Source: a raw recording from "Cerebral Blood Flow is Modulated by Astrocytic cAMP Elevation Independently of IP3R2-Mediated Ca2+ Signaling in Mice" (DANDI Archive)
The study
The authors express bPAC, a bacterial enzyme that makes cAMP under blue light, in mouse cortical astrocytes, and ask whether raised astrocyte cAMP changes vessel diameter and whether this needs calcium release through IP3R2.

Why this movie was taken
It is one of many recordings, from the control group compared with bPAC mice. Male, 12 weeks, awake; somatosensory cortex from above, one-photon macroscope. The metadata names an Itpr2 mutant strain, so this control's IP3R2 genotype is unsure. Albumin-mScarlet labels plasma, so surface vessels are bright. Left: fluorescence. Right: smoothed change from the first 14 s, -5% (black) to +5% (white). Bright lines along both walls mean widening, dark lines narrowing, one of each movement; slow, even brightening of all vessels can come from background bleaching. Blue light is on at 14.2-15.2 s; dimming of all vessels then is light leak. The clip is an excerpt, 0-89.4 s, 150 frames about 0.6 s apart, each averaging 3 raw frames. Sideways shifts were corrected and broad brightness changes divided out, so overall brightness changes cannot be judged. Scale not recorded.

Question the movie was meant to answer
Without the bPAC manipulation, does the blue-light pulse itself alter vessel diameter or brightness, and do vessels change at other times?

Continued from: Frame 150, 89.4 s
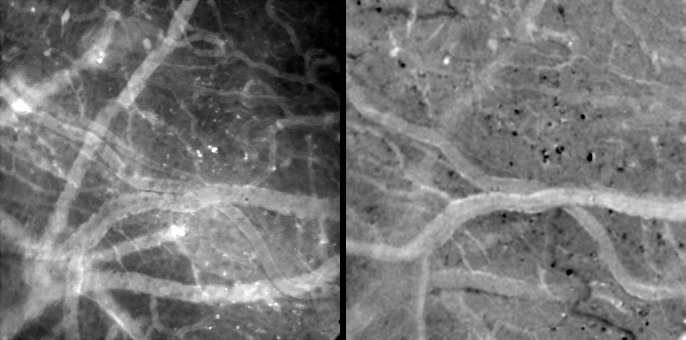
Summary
Pial arteries set inflow to the awake cortex through smooth-muscle tone, while veins collect blood from many tributaries. Labelled plasma let both be followed. The slender probable artery swung by small amounts throughout, about every 4-10 s: paired wall lines show widening at 8.4 s, before the light, and again around 14-18, 38, 48-49, 58, 68 and 80 s, with narrowing at 24.6, 41, 46-47, 50-53 and 71 s. The large lower vessel, also probably arterial, followed a different course. It widened clearly at 15.6-18.0 s, just after the pulse, and at 51.6-54.0 s, when the steep vessel widened too and the slender artery was narrow. Both episodes began with brain movement. The veins mostly kept their width but changed plasma content within one or two seconds. Plasma-rich fronts moved down small veins at 45-47 s and down the diagonal vein by 69.6 s; most large veins stayed plasma-rich from about 51 to 59 s. In the trunk, streams from separate branches ran side by side (43.8 s) until plasma-rich blood filled it at 89.4 s. Varying red-cell fraction is the likely cause, though red cells were not imaged. Late, even arterial glow (60.0 s onward) may be background bleaching.

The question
The movie answers partly. A brief response does follow the pulse: strong tissue movement appears in the first sample with the light on (14.4 s), and both walls of the large lower vessel brighten from 15.6 to about 18.0 s. Three other control recordings, one from this mouse, also show vessels widening within 1-2 s of their pulse, so it is probably not chance. It need not be direct: the same vessel widened more at 51.6-54.0 s, after movement without light, which favours startle or arousal. Light can evoke behaviour through the retina [PMC4686123], but blue light can also relax arteriolar muscle directly [PMC5290324], and the dose here is unknown. No sustained diameter response followed. Vessels clearly change at other times: the diagonal vein was already plasma-rich and the trunk plasma-poor at 0.0 s, and the slender artery widened at 8.4 s. That artery was widening again from about 13.8 s, before the light, so its lines at 14-18 s are not evidence of a response. During the pulse some vessels dimmed, as light leak would do, while the curved venous stream stayed bright. Broad brightness was divided out, so a global effect cannot be judged. The uncertain genotype limits generalisation.

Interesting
1. Trunk-vein blood stays in lanes matching its source branches (43.8, 75.6, 78.0 s), and late on a plasma-poor core is flooded every 2.4-3 s. Unequal red-cell fraction among tributaries could report different drainage territories. I am fairly sure of the lanes, less of the cause. Labelling red cells as well as plasma would test it.

2. Separate veins refill together: the far and diagonal veins covary closely through the clip (correlation about 0.9 for fast changes), the trunk and leftward branch less, the lower and forked branches weakly. They also tend slightly to be plasma-rich when the slender artery is narrow. Confidence is good for the covariation, low for the cause, which could be cardiac output, breathing, upstream arterial tone or a common feeder. Faster imaging with ECG, respiration and movement recordings would test it.

3. The slender artery's segments move together (correlation about 0.9), yet hardly with the steep and lower vessels (about 0.1 or less), and at 51-53 s they move oppositely. The slender artery's pace fits the 0.05-0.25 Hz vasomotion band of awake mice [PMC12361817]. During running, pial arteries dilated whereas most dural vessels constricted [PMC4181491], so some of these vessels may belong to different layers or territories. Confidence is moderate that widths change and low on mechanism. Depth-resolved imaging with pupil and motion tracking, and smooth-muscle calcium imaging, would separate these.

